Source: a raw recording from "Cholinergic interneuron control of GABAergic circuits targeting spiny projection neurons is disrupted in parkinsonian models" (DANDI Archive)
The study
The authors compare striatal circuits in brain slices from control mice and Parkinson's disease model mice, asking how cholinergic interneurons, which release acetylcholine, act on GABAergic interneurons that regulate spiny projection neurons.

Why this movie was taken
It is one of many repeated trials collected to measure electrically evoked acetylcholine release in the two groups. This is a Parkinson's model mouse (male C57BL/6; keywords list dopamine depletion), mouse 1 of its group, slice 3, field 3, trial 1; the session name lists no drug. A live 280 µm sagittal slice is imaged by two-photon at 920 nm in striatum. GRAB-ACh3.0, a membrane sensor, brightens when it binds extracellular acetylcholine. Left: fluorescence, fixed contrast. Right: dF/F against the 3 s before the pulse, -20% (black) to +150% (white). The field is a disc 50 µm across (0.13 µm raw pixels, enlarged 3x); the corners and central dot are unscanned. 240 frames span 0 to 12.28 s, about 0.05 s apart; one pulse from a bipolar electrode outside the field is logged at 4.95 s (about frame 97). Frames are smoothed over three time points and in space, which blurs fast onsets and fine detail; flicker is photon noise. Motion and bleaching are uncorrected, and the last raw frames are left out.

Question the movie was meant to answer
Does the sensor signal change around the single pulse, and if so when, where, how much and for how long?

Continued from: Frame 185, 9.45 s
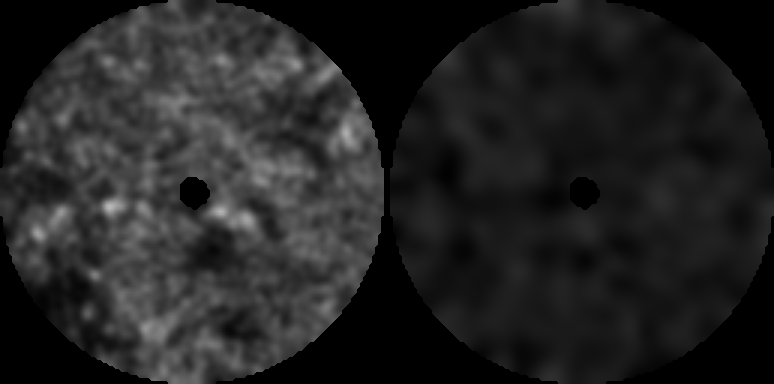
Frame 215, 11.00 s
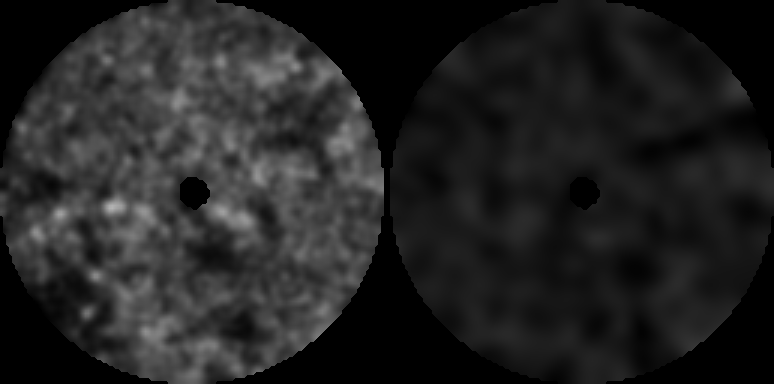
Acetylcholine remains near its pre-pulse level from about 4.5 to 6 s after the pulse, so ongoing release and hydrolysis still appear balanced, with no late release phase. The faint raised patches in GRAB-ACh3.0 dF/F, such as the one below the centre at 10.48 s, do not hold their shape or place. The 6.89 s site does not recur either.

The field average levels off near −4%, changing by only about half a point over this interval. That is the expected end of the decelerating bleaching that began before the pulse, and it makes a cholinergic pause a still poorer explanation.

The local dips also look non-synaptic: one at 9.71 s falls in the sensor-poor lower-left gap, and a narrow streak at 11.00 s runs along the sensor-poor upper-right region toward the rim, where a bright spot also looks duller. Noise or a slight tissue shift could produce this; diffusing acetylcholine would be unlikely to fall along so sharp a line.

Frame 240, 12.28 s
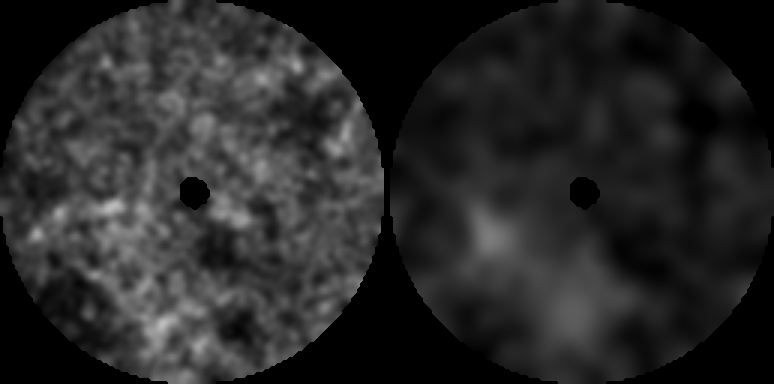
Cholinergic axons in part of the field have probably just released acetylcholine spontaneously, about 7.2 s after the pulse. GRAB-ACh3.0 stays near baseline through 12.13 s, then rises over three frames from 12.18 s to fill a patchy area about 25 µm long. One focus, left of and below the centre, goes through about 20% and 50% to 60%, and another, some 14 µm away toward the lower rim, through about 15% and 35% to 40%. Raw fluorescence brightens there too, in ordinary neuropil, while landmarks move by less than 0.1 µm, so neither a dim baseline nor movement explains it well.

Both foci rise together and as fast as the smoothing allows, which fits an action potential invading several release sites better than acetylcholine spreading from one to the other. The rise is far larger and broader than the 6.89 s event. Confinement to one region suggests a few axon branches, perhaps of one interneuron, rather than the wide recruitment the pulse caused; the delay also argues against late evoked release.

The signal lasts more than one raw frame, so a momentary artefact is unlikely, but the recording shown ends here and its decay cannot be checked.

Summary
Cholinergic axons in this striatal slice probably release acetylcholine from many sites, and acetylcholinesterase clears it while GRAB-ACh3.0 reports the balance outside cells. From 0 to 4.83 s there was no release event; the whole field dimmed smoothly by about 8 points, most likely by bleaching, and tonic acetylcholine could not be judged. The pulse at 4.95 s then recruited release across the whole field. The first trace at 4.88 s reflects temporal smoothing, and the rim's initial lag at 4.93 s probably reflects scan order. Occupancy peaked at about 4.98–5.04 s, near 90% dF/F in both middle and rim and about 110% along the upper edge. Decay began by 5.09 s and was broadly shared, as expected from clearance throughout the neuropil. The middle passed half its peak by about 5.24 s and was near 12% by 5.55 s, but a slow tail of about 10% lasted past 6 s and faded by about 7.4 s. During that tail a lower-right site rose a second time, to nearly 50% at about 5.8 s. A small site rose to 35% at 6.89 s, and a regional rise began at 12.18 s; both are probably spontaneous release. No field-wide second phase or undershoot followed.

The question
Yes: the signal changed strongly around the pulse, and this trial answers the question clearly for the field as a whole. The rise (4.88–5.04 s) involved nearly all the neuropil, averaged about 85% dF/F, and took about 0.1 s or less. Decay had two parts, a fast one with a time constant of about 0.2 s (0.25–0.3 s if its first half-second is fitted alone) and a slow one of about 1–1.5 s holding roughly a fifth of the response. The answer is only partial for exact onset, true peak and fine spatial differences, because smoothing, scan order and noise limit them. The sensor's own unbinding may also set the decay. In four other fields compared (one control, three from Parkinson's model mice) the half-decay times overlapped this one, but the signal was 0–4% above its pre-pulse level by 6.0–6.2 s against 8% here. The control field peaked lower, near 55%, but single trials cannot show an effect of dopamine depletion, nor any interneuron response.

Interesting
First, the patchy rise from 12.18 s, about 25 µm long with two foci reaching 40–60% together, could be spontaneous release from branches of one or a few cholinergic interneurons. Confidence is moderate to good, since it spans three frames, though its decay was not recorded. Longer unstimulated recordings, with tetrodotoxin and paired interneuron recordings, would test this.

Second, sites on the lower-right side held near 35% from 5.4 s and then climbed again to nearly 50% at 5.75–5.86 s, which points to delayed local release rather than slow clearance alone. Confidence is moderate: the rise is far above noise, but it occurs in one trial. Repeated trials should show whether it recurs, and tetrodotoxin or partial acetylcholinesterase block could separate release from clearance.

Third, the pocket beside the centre responded only weakly, near 30% at peak. Its outer bright spot kept almost the same raw brightness throughout while the neuropil around it doubled, and landmarks moved by less than 0.2 µm, so autofluorescent material or internal sensor is likelier than a focal shift. The weak response is fairly certain; its cause is not. Saturating acetylcholine and a sensor-free or mutant-sensor control would separate these.

